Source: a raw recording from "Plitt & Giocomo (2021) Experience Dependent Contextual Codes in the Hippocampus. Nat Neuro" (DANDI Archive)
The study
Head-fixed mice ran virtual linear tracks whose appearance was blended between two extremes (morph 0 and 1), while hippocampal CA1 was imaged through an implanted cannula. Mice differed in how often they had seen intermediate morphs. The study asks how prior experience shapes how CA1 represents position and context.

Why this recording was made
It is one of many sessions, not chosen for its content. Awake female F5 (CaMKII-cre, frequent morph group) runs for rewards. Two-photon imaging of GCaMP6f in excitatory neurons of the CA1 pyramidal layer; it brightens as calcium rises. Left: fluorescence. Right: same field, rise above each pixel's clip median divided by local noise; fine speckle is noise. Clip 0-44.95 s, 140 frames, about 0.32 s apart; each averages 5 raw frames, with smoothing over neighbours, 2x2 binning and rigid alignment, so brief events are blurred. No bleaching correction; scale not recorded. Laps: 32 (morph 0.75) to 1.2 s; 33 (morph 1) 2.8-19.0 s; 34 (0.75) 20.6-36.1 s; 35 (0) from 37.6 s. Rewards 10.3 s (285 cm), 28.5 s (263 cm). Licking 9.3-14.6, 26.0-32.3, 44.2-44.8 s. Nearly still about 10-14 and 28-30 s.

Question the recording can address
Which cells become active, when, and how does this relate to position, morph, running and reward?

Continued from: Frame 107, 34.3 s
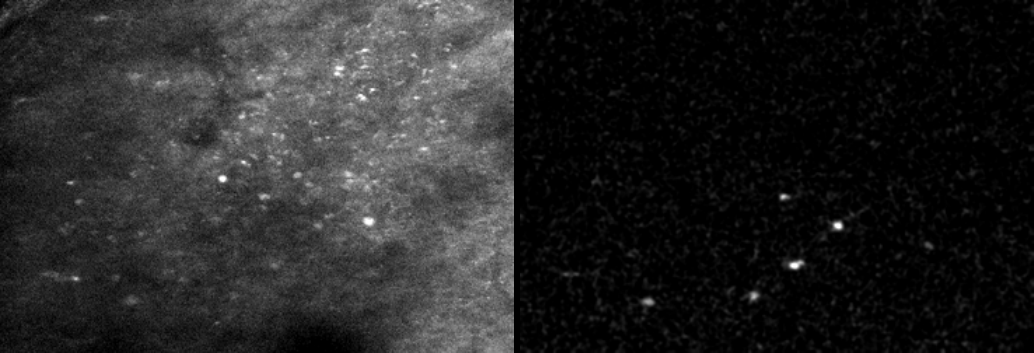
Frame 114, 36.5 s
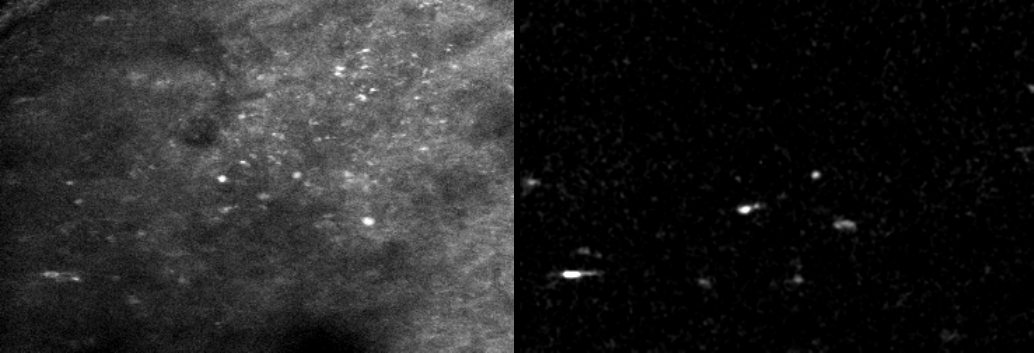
CA1 carries its late-lap set to the end of lap 34, then recruits a new group as the lap ends at 36.1 s. The cell left of the right high-baseline soma peaks near 34.6-34.9 s and is almost gone by 35.6 s, fitting a strong but brief burst, while the lower pair clears more slowly. The middle cell that was fading at 34.3 s strengthens again to 35.6-35.9 s before falling, so it fired a second bout rather than simply clearing calcium; it had also fired late in lap 33, beyond about 400 cm. An upper cell active briefly around 34.9 s had done the same, so both support late-track firing shared across the two morphs.

A cell just below the left high-baseline soma emerges at 36.2 s and is strong by 36.5 s, the same cell that fired at the lap 33 boundary. It was silent after lap 32, which was also morph 0.75, so neither the boundary nor the morph just run is enough to drive it. At lower left an elongated structure flares; it lies beside, and is separate from, the one raised early in lap 33, which stays flat. It was not evident at the other boundaries, so the sets overlap only partly. Firing may have begun before the lap ended, leaving the trigger unresolved.

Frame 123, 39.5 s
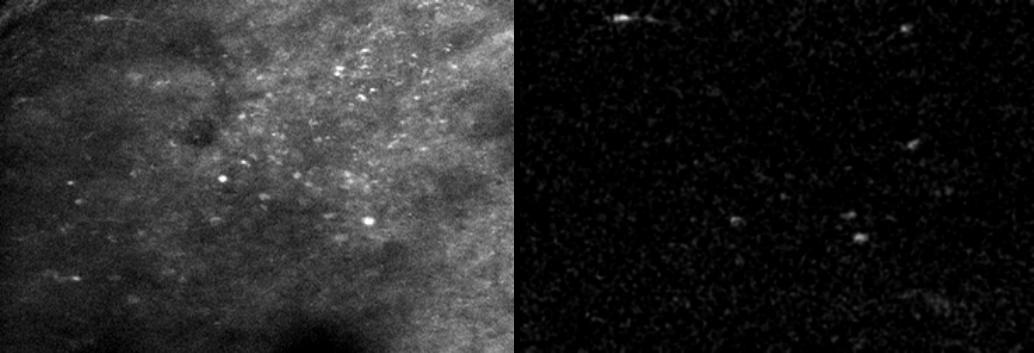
CA1 drops its between-lap set almost together as F5 enters lap 35 (morph 0), then recruits only a small, weaker group in its first 2 s. During the gap, a close pair left of the right high-baseline soma surges by 36.9 s and stays strong to 37.5 s, its left member lasting longest. The same pair was active, more weakly, at the lap 33 boundary but not after lap 32, so boundary firing recurs at variable strength. The elongated structure that flared in this gap has mostly faded by 37.5 s. By 38.2 s nearly all this set is gone, so its firing had probably stopped around the lap's start.

An upper-right cell with a probable dendrite rises just before the start, as it did more weakly in both earlier gaps, and so may mark the approach to a new lap whatever the morph. A far-right cell follows, as it did in the first second or so of lap 34 but not lap 33; both weaken by 38.8 s. A cell below the left high-baseline soma peaks at 38.8 s, distinct from the boundary cell beside it. At upper left, a cell with a long process builds to 39.5 s; it is not the lap 33 reward-time cell, which lies lower and further left. One morph 0 entry cannot show remapping.

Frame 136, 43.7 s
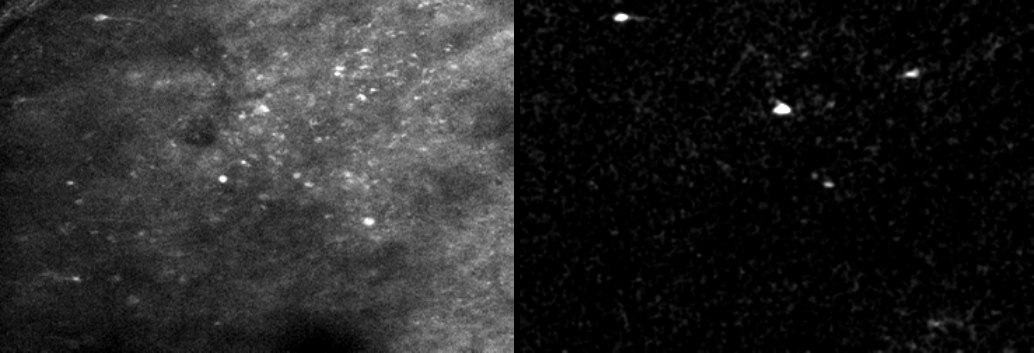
CA1 recruits a brief wave of pyramidal cells early in lap 35 (morph 0), goes nearly quiet, then activates a new group just under a second before licking is first recorded at 44.2 s. By 40.1 s the recurring cell between the high-baseline somata, one left of the right soma and an upper-right cell with a probable dendrite are strong. F5 is then near 100 cm, whereas the first two fired mainly late in lap 33, and the recurring cell late in lap 34 as well. That shift is what remapping would look like, but a single pass could equally show stray firing. Most have faded by 40.7 s; only the one by the right soma persists past 41.4 s, probably through longer firing.

At 41.4 s the upper-left cell flares, its long process brightening and a fainter one appearing on the opposite side, as expected if a strong burst loaded several dendrites. The long process falls to half within about 0.6-1 s and the soma in about 2 s, again fitting faster dendritic clearance.

An upper-middle cell, barely detectable at 43.0 s, is strong from 43.3 s, and an upper-right cell has risen by 43.7 s. The lull-then-recruitment pattern thus appears in all three morphs shown, and here licking cannot have started it. F5 has slowed to about 9 cm/s, as on the other approaches, so position, slowing and anticipation remain possible, and shared timing does not mean shared cells.

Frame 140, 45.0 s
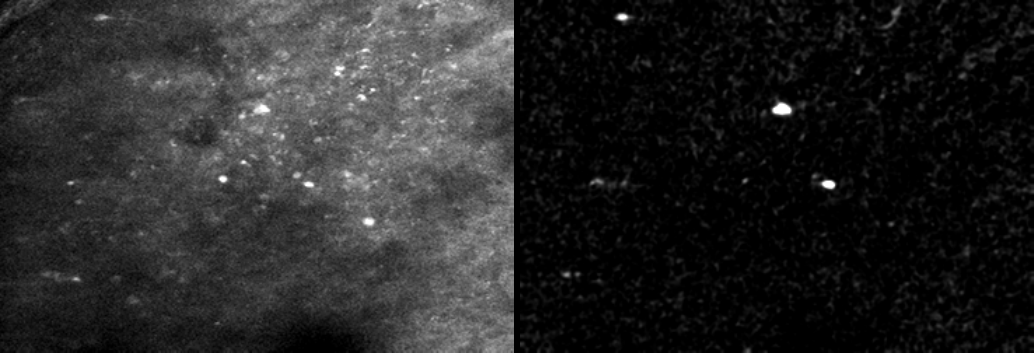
CA1 narrows to two strongly active pyramidal cells as F5 begins licking in lap 35 (morph 0). The upper-middle cell stays intense for over a second, so it has probably kept firing, though slow clearance after a large burst could contribute. A cell between the two high-baseline somata, weak at 43.7 s, is strong by 44.0 s and stays so to the end. Its rise begins before licking at 44.2 s, but temporal smoothing leaves the order of its main increase uncertain. It is the immediate neighbour of the cell that fired at about 180-220 cm in laps 33 and 34, yet separate from it, and that cell stays at baseline here although F5 has reached about 187 cm. This is what context-dependent place coding would produce, but one slow, unfinished approach cannot show it.

The upper-right cell is almost gone by 44.3 s, fitting a brief burst, while the upper-left cell loses its remaining process and dims. At far upper right a thin curved process brightens by 44.6 s without an obvious soma, probably a dendrite whose cell body lies out of focus.

Across three laps, sparse sets hand over in turn and reorganise around licking, consistent with place coding, but position, slowing and reward anticipation remain confounded for most cells, and a single, incomplete morph 0 lap cannot establish remapping.

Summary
CA1 kept only a few pyramidal cells strongly active at once and changed the active set within seconds. Bursts load GCaMP6f somata with calcium, and signals fade as firing stops and calcium clears. In the morph 1 lap, sets handed over from about 3 to 8 s, with a lull near 5 s. Activity thinned near 9 s, and a new set rose from 9.7 s as F5 slowed, licked and reached reward at 10.3 s. Those cells faded during the stop, and near-silence lasted until 15.5 s. New sets then formed at 16-18 s, with others around the lap boundary at 19 s. Lap 34 (morph 0.75) repeated this outline: a lull, recruitment from 27.8 s near reward at 28.5 s, quiet until F5 moved off at about 32 s, renewed activity from 32.7 s, and a boundary set by 36.5 s. Early lap 35 (morph 0) brought a brief wave near 40 s, then a lull, then two strong cells from 43.3-44.0 s as licking began.

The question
The movie answers partly. Many active cells can be matched by site. Of 40 sites clearly active in lap 33 or 34, 11 were active in both, and seven of these fired at similar positions, mostly in the last third of the track; cells matched across laps better than cells paired at random. One middle cell fired at about 180-220 cm on both, lasting longer when F5 crossed that stretch slowly. Over the first 190 cm almost no sites were shared between these laps, which could be morph or lap-to-lap variability. Two boundary sites recurred after laps 33 and 34 but not after lap 32, and one upper-right cell rose before all three lap starts. Several rises came before reward and, in lap 35, before recorded licking, so neither started them. Quiet during both stops fits loss of running, with activity back within about 1.5 s or less of moving off; but the field was also quiet at about 5 s during fast running, and in five other clips, two from this mouse, activity did not rise with speed. One lap each of morph 1 and 0.75, plus part of morph 0, cannot establish place fields or remapping.

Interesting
1. Two cells that rose together before the lap 33 reward came apart in lap 34. An upper-right cell again rose about half a second before reward, although reward had moved from 285 to 263 cm. A cell between the high-baseline somata ignored that reward and fired only as F5 moved on, near 280-310 cm, then again beyond 400 cm as in lap 33. They could be reward-relative and track-relative cells, as described in CA1 elsewhere (PMC12229899). Identity is fairly sure, tuning is not; many laps with varied reward positions would test it.

2. In morph 0 at about 187 cm, an immediate neighbour of the 180-220 cm cell is active and that cell is silent. This may be context-dependent coding, or chance on one slow approach. Comparing many morph 0 and morph 1 laps would decide.

3. Thin processes lost signal before their somata. In the upper-left cell at 41.7 s the process fell to half in 0.6-1 s and the soma in about 2 s, so noise alone does not explain it. Dendrites may clear calcium faster, or the soma may have kept firing. I am moderately confident they are dendrites; faster imaging of sparsely labelled cells would show whether decay rates truly differ.

